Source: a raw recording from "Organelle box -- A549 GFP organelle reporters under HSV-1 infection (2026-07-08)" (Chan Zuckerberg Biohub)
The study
Live A549 human lung adenocarcinoma cells, each well carrying one GFP-tagged organelle marker (SEC61B, TOMM20, TOMM70, PEX3 or ATP1B3), are filmed uninfected or with mCherry-tagged herpes simplex virus 1 (HSV-1) added at MOI 3. Imaging is on an Andor Dragonfly spinning-disk confocal.

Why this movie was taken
It is one of 32 infected fields (wells B1, C1) with the SEC61B marker; 18 uninfected fields (A1, D1) are the control. The collection allows organelles to be compared with and without virus; nobody chose this field for what it shows. Four panels of one field: top left, GFP-SEC61B (endoplasmic reticulum), maximum projection that may not span the whole cell depth; top right, label-free phase, one plane; bottom left, viral mCherry, which fills infected cells, one plane; bottom right, Hoechst (DNA), one plane. Seven frames, at 0, 3, 6, 9, 12, 15 and 18 h after virus was added; 0.351 µm per pixel. Fluorescence is reduced in size, at gamma 0.7 with fixed contrast; the brightest parts can saturate. Bleaching, drift and focus are uncorrected. Cells can move, divide or detach unseen between frames.

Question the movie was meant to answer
Do the ER marker, cell shape, nuclei and viral mCherry signal change over 18 h after virus is added, and if so when and in which cells?

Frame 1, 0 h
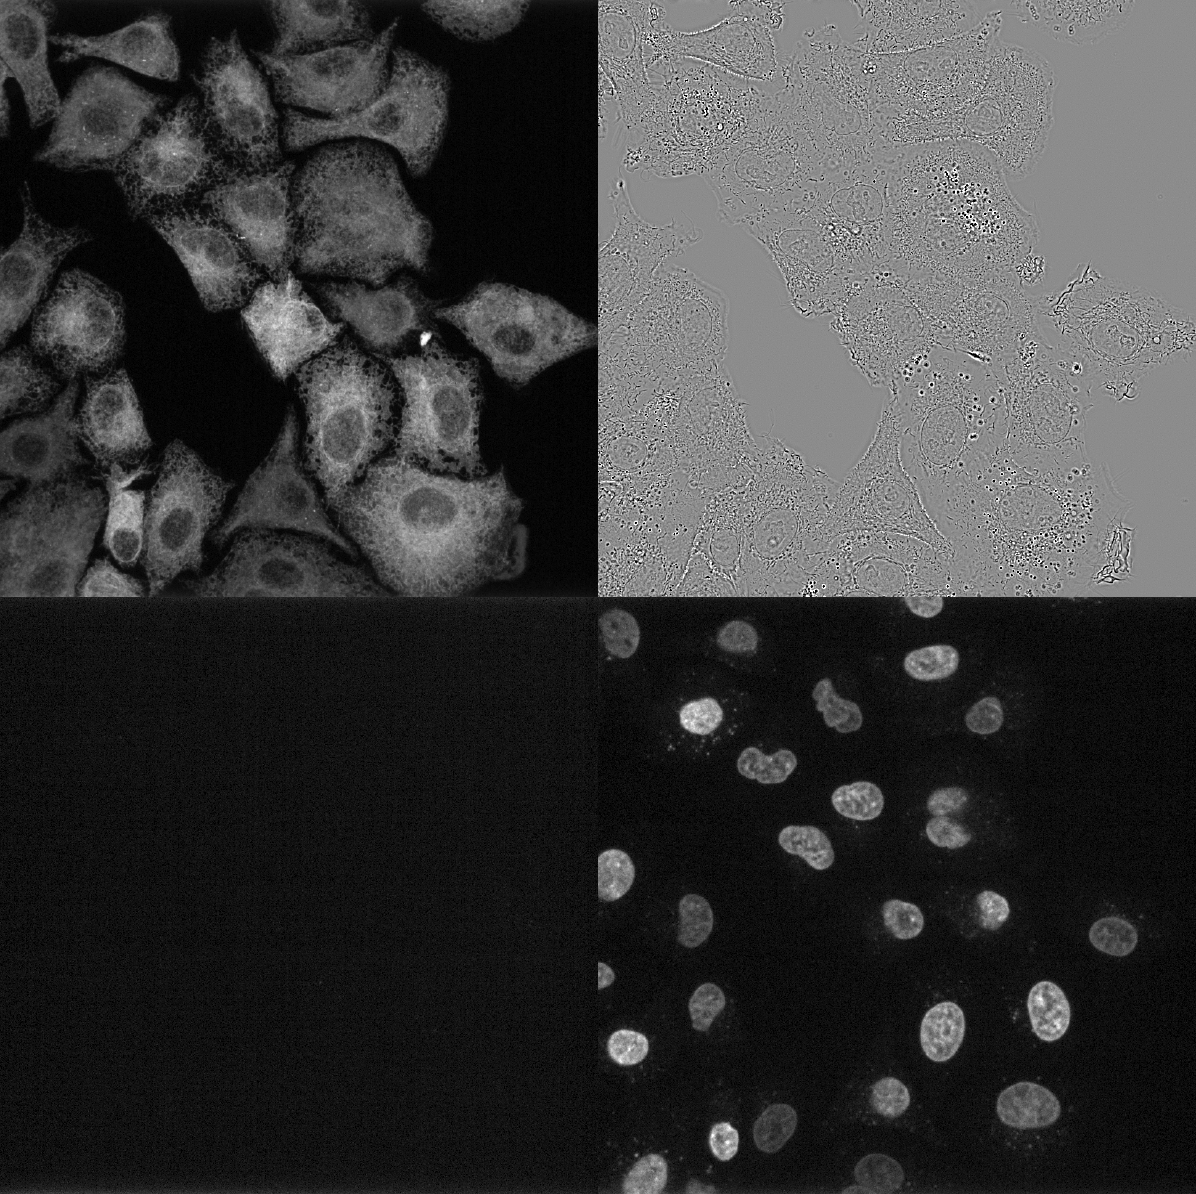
These A549 lung carcinoma cells are about to face a virus that uses both compartments labelled here. SEC61B belongs to the translocon, the channel through which ribosomes feed secretory and membrane proteins into the endoplasmic reticulum (ER), so GFP-SEC61B outlines that membrane system. From other work, HSV-1 fuses with the cell, its capsid travels to a nuclear pore, and its DNA is transcribed and replicated in the nucleus. Viral glycoproteins are made at the ER, and new capsids leave through the nuclear envelope, which is continuous with it. The mCherry signal should therefore report viral gene expression rather than virus merely attaching.

At 0 h the cells look uninfected: no cell has mCherry above background, as expected before viral protein can be made. The ER is dense around the nuclei and thins into a lacy network toward the cell edges, with marker level varying between cells. The cells are spread and flat, many touching neighbours beside open substrate, and phase shows granules or droplets, abundant in some. Most nuclei are smooth ovals with textured chromatin and nucleolus-like dark areas; a few are lobed, and one large cell appears to hold two. This variety precedes any viral effect and probably reflects the cancer line, so each cell is best compared with itself.

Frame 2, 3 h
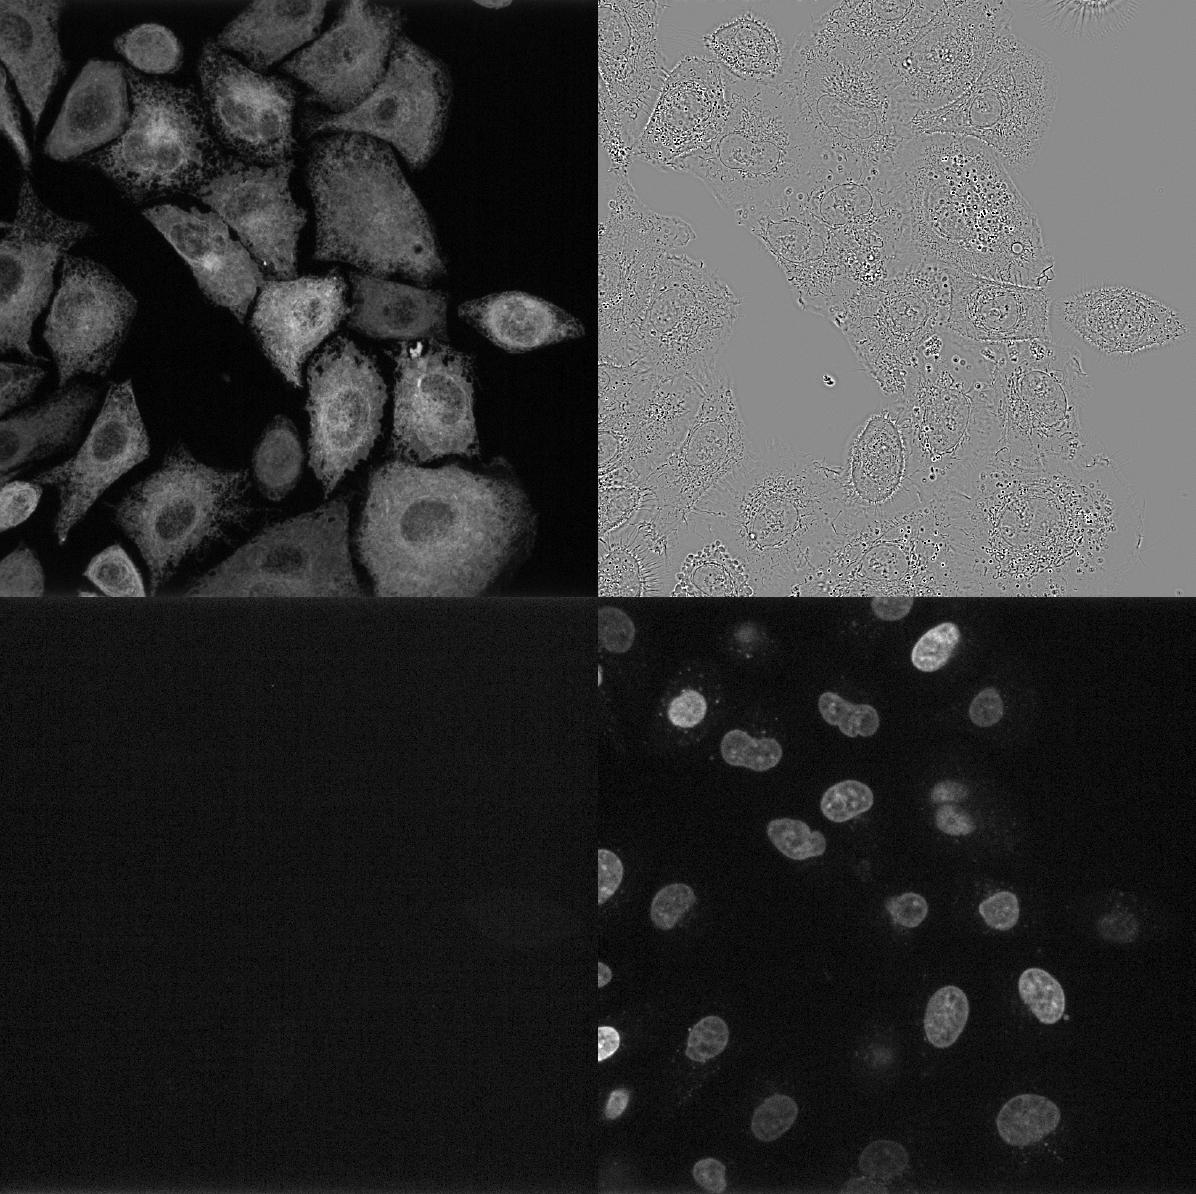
A few cells have let go of much of their substrate while the rest stay spread, so the early response is uneven. The isolated cell beside open substrate has drawn in to a spindle, and the triangular cell bordering the central gap and a tailed cell near the upper edge have become compact ovals. Their nuclei are now dim and blurred, probably because the rounding cells grew taller and lifted them out of the single Hoechst plane, rather than because DNA was lost.

The isolated cell carries a faint trace of mCherry, and the retracted triangular cell a fainter one; the retracted upper-edge cell has none. So two of the three cells that pulled in first may already be expressing viral genes, and early infection is the likeliest cause of their retraction. In other work, detectable mCherry expression from HSV-1 began in most cells between about 100 and 300 minutes (PMC5671993). Ordinary motility could still explain one cell, but in two uninfected fields cells covered more substrate over the same 3 h.

Elsewhere the ER still surrounds intact nuclei, though it looks less lacy in several cells, and the large binucleate cell has gained a round, ER-free vacuole.

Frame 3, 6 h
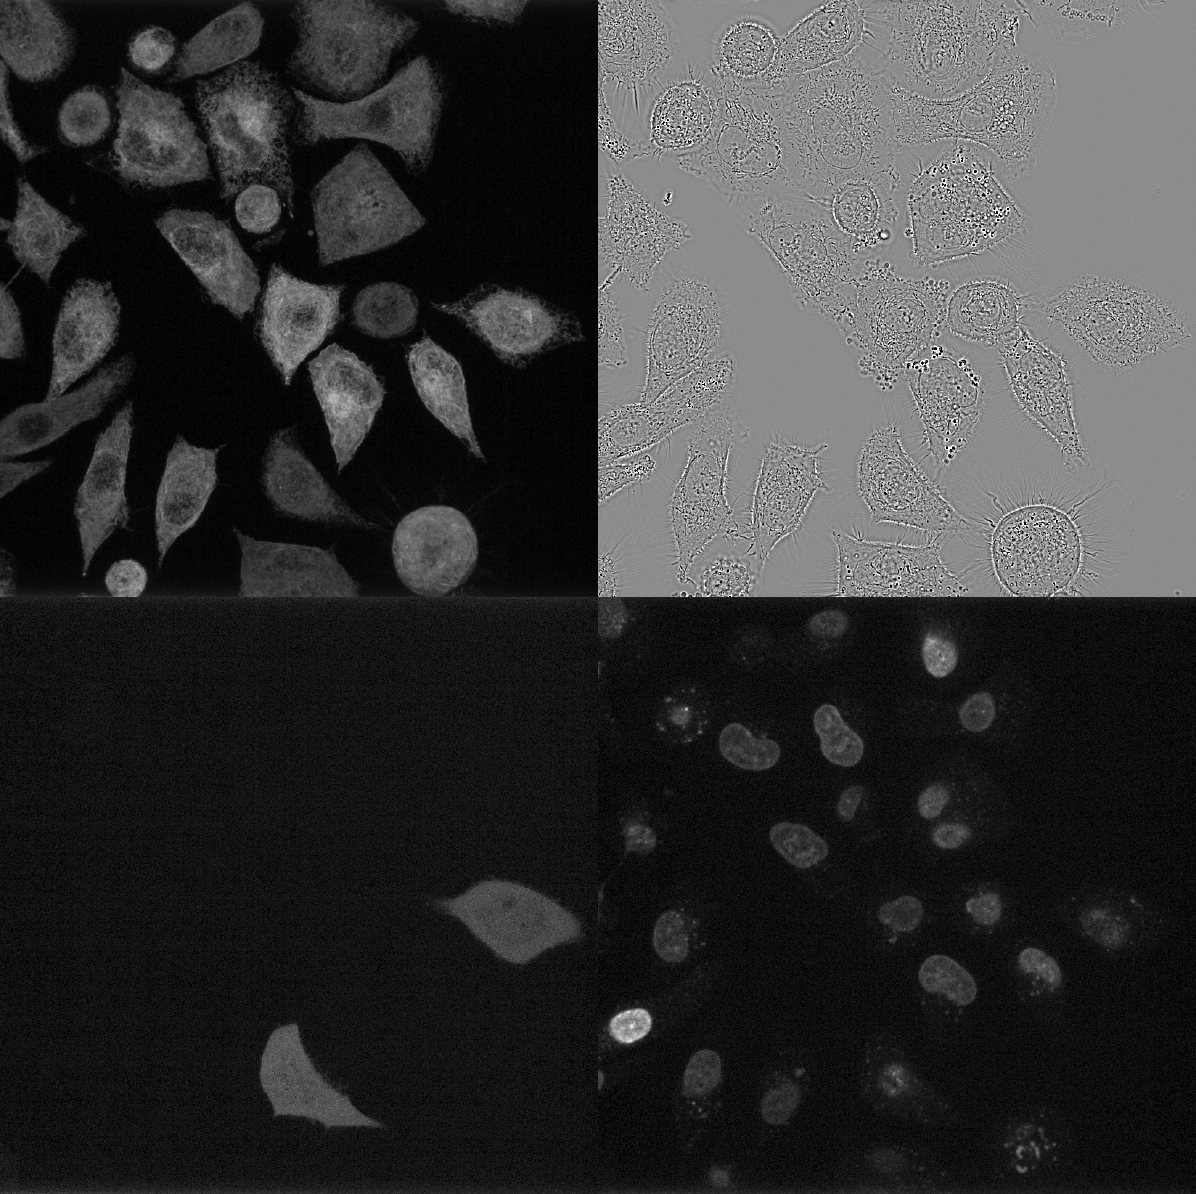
Viral gene expression is now unmistakable in two cells, the isolated cell and the one bordering the central gap. Both had drawn in by 3 h, and both have since re-spread with tapered tails, so their retraction was reversible. The mCherry is diffuse through cytoplasm and nucleus, consistent with soluble reporter.

Retraction has meanwhile spread to most mCherry-negative cells: neighbours have separated into spindles and rounded cells, and the large cell at the lower edge has become a ball on retraction fibres. ER-bearing cells cover about 45% of the field, down from 66% at 0 h, whereas coverage rises over the same hours in two uninfected fields filmed the same way. Imaging alone is therefore an unlikely cause; these cells are probably infected but below detection, or responding to virus contact or to something added with it. The rounded, still-negative cell near the upper edge shows that rounding alone does not predict mCherry. The ball resembles a mitotic cell, but it lacks the compact bright chromosomes of dividing uninfected cells. Its Hoechst specks could be cytoplasmic dye beneath a lifted nucleus, and chromosomes above the plane would be missed.

The ER loses its lacy margin where cells retract, probably packed by shape change, and regains some in the re-spread isolated cell.

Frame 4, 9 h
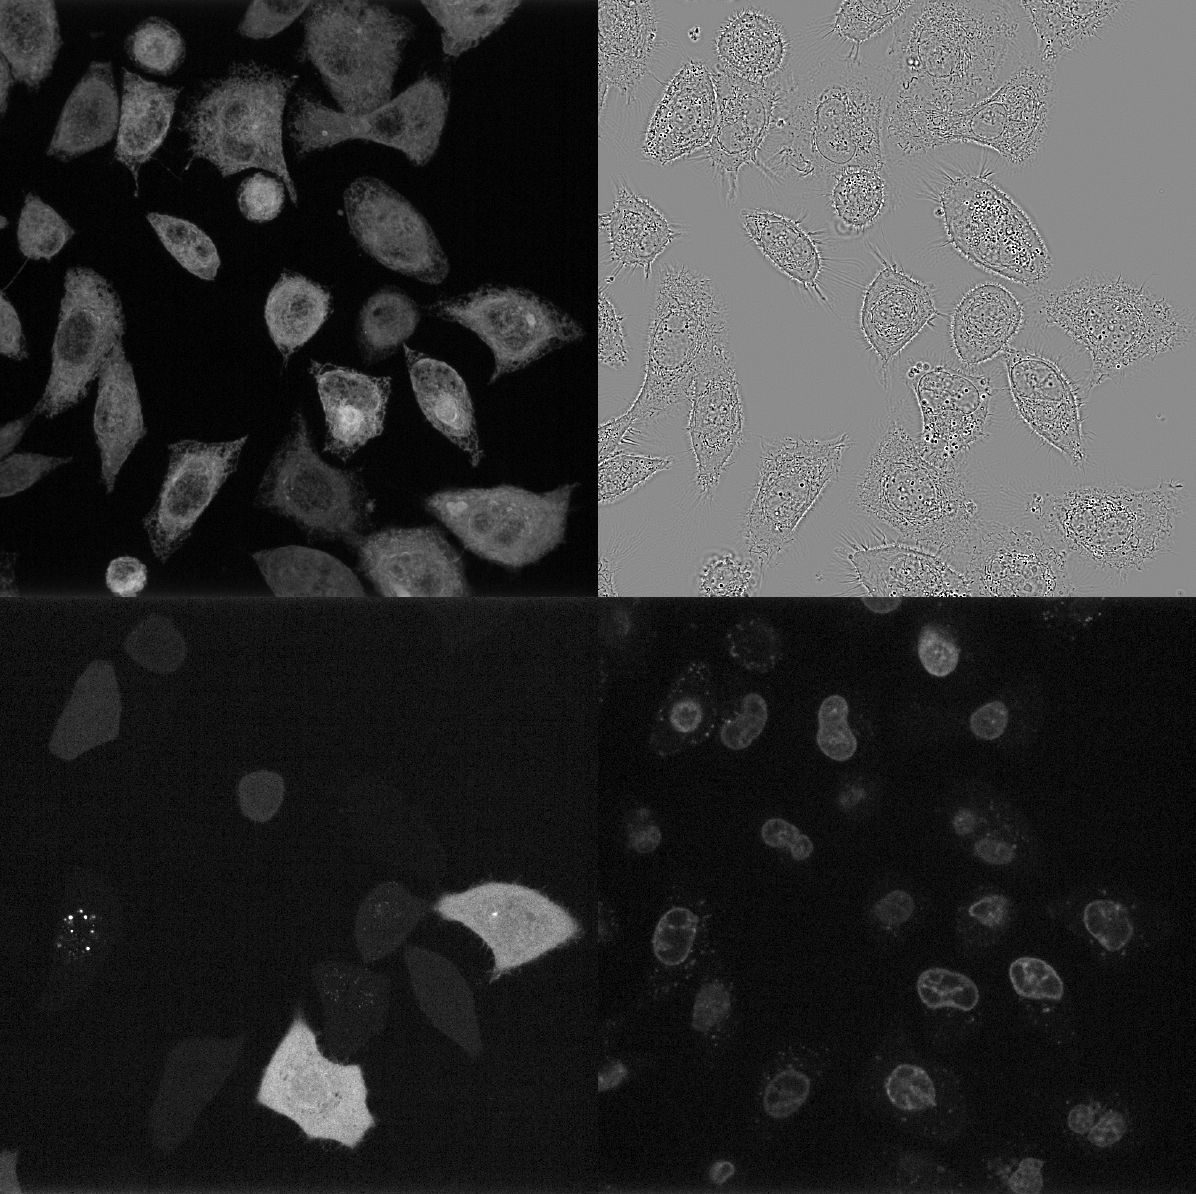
Infection is advancing from early expression in two cells to a staggered wave. Those two now have much stronger mCherry, and several others have crossed detection weakly, including three neighbours near the isolated cell. The formerly negative rounded cell near the upper edge is also positive, so its rounding may have preceded detectable expression. Other retracted cells remain negative. One faintly positive cell has bright mCherry puncta over its nucleus, possibly reporter aggregates or vesicles.

In the two brightest cells and some weaker ones, including the punctate cell, Hoechst outlines the nuclear rim and coarse strands around dim spaces. In other work, expanding HSV-1 replication compartments push chromatin to the nuclear edge like this (PMC6832731). Well-focused nuclei in uninfected fields keep filled, textured chromatin, so focus alone is a poor explanation.

Two weakly positive neighbours hold a dense SEC61B mass beside the nucleus while keeping a peripheral network. Several cells had comparable juxtanuclear concentrations at 0 h, and uninfected cells have them too, so this is probably ordinary perinuclear ER made compact by retraction rather than a sign of viral remodelling.

The lower-edge ball is gone; flattened cells lie there, one with two nuclei or one lobed nucleus. Re-spreading or unseen mitosis could explain this, so division remains open.

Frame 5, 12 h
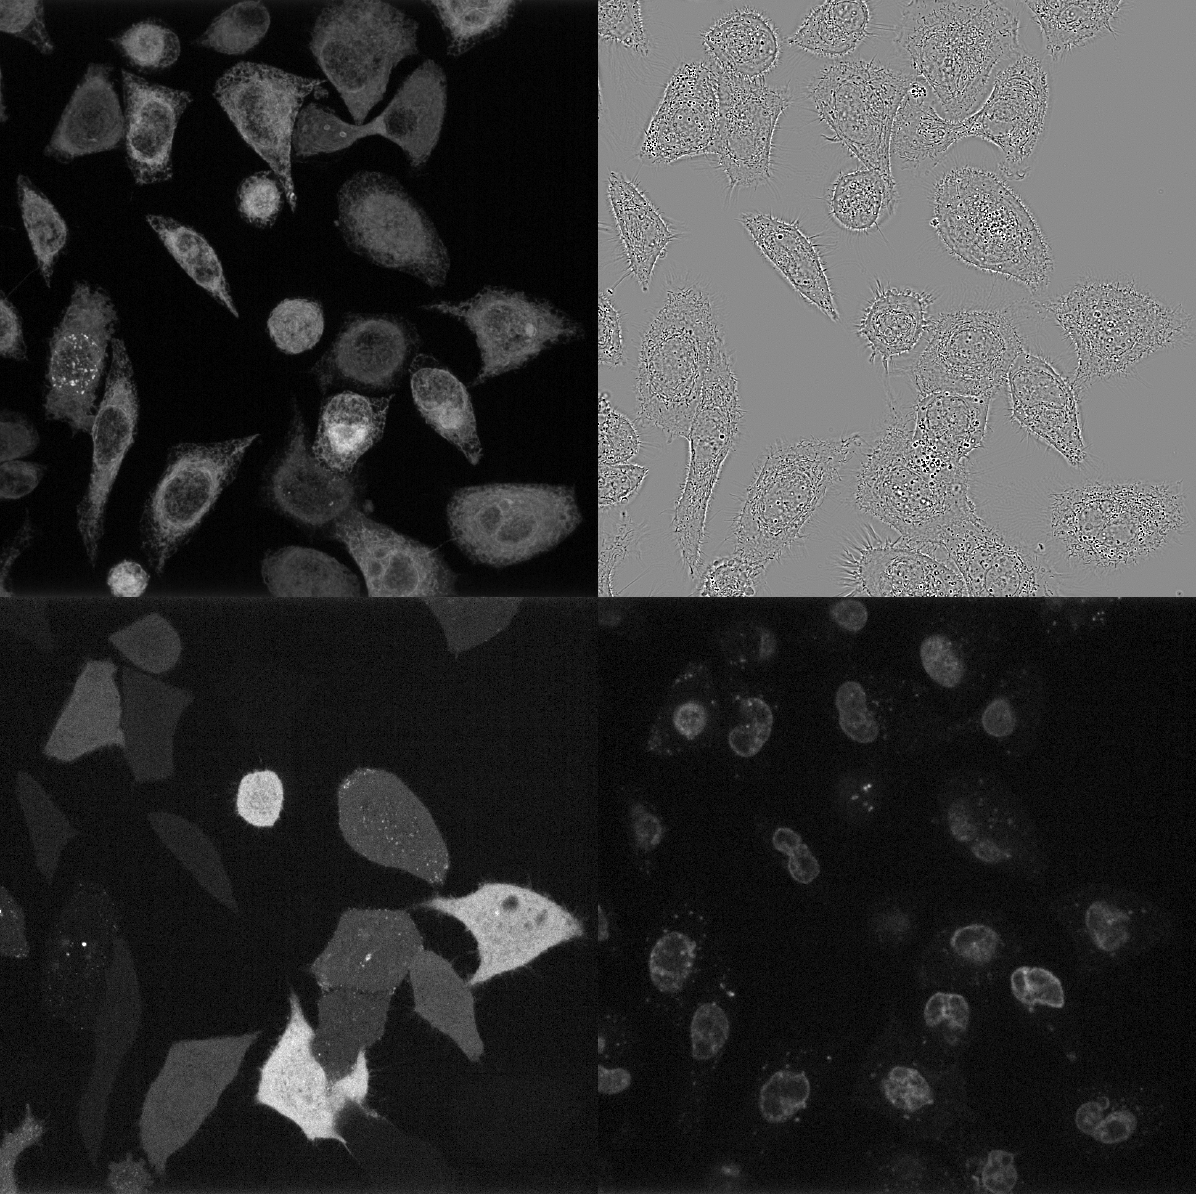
Viral expression is spreading asynchronously, probably because cells began infection at different times or took up different amounts of virus; in other work on HSV-1, onset differed by more than 3 h between cells exposed together (PMC5671993). The small round cell beneath a neighbour's tail jumps about eightfold, reaching the level of the first two positives. The big oval cell goes from nearly negative to clearly positive, and several spindle cells cross detection.

Rounding and expression remain uncoupled. The small round cell brightens without spreading, the round positive cell in the cluster beside the isolated cell flattens, and another cell balls up while still mCherry-negative.

The dense SEC61B mass persists beside the nucleus in the same two cells as their mCherry rises. Most other positive cells keep a spread network. Nuclei in this cluster still show Hoechst at the rim around dim spaces, consistent with replication compartments.

The cell with mCherry puncta has lost most of them and keeps only faint diffuse mCherry, but bright SEC61B puncta have appeared within and along the outline of its nucleus. They do not coincide with its mCherry puncta, so bleed-through or shared autofluorescence is unlikely. They suggest that the marker is gathering in membrane at or against the nuclear envelope.

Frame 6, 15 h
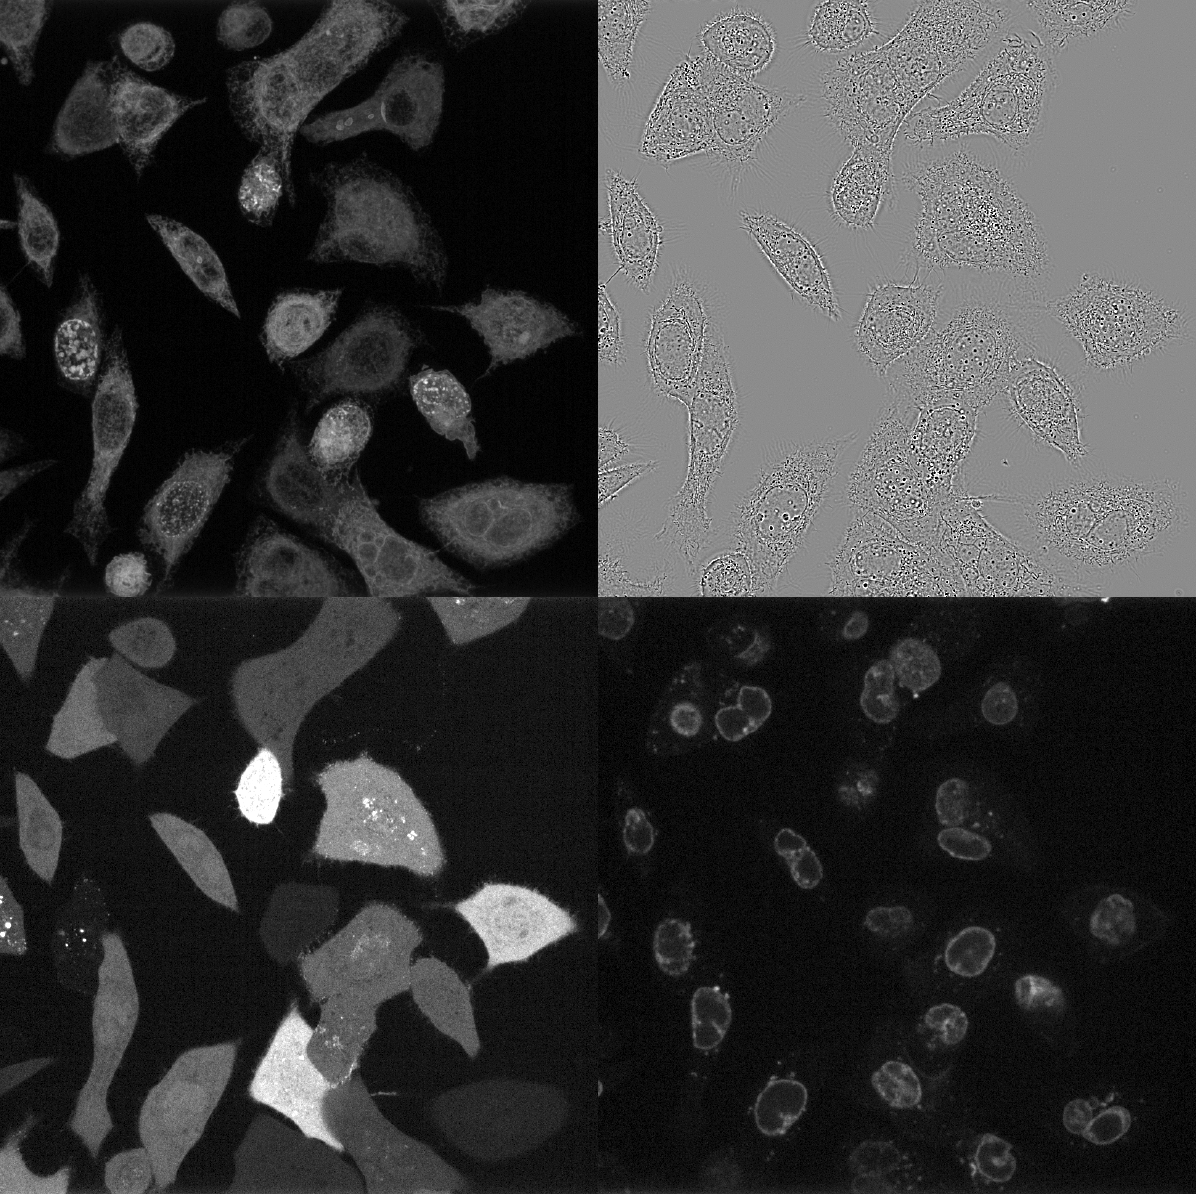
Viral expression has now reached nearly every cell in the field; the elongated upper-right cell is still negative and a small cell at the upper edge is barely above background. Late starters may be slow first infections or a second round from neighbours. The formerly negative ball re-spreads as it becomes faintly mCherry-positive, and the round cell under the tail overtakes the first two positives. That tailed cell and its upper neighbour, separated by a gap at 12 h, now form one body with similar mCherry and similar SEC61B around two nuclei, so they may have fused. Even mCherry alone would not show this: the central spread cell and the neighbour below match in mCherry too, but differ widely in SEC61B.

Several nuclei that held textured chromatin, notably in the central spread cell and the lower spindle cell, now show a thin Hoechst rim around a dim interior. In the central cell mCherry begins to gather in that interior, about 1.3 times its level around the nucleus. This strengthens the case for viral replication compartments pushing host chromatin to the edge and collecting a viral product.

SEC61B has broken into coarse patches that fill the nuclear outline in several cells, including both that held a dense mass. They probably lie in perinuclear ER or nuclear envelope, but a projection cannot place them. The punctate cell shows them strongly while still mCherry-dim, so patching does not track reporter level.

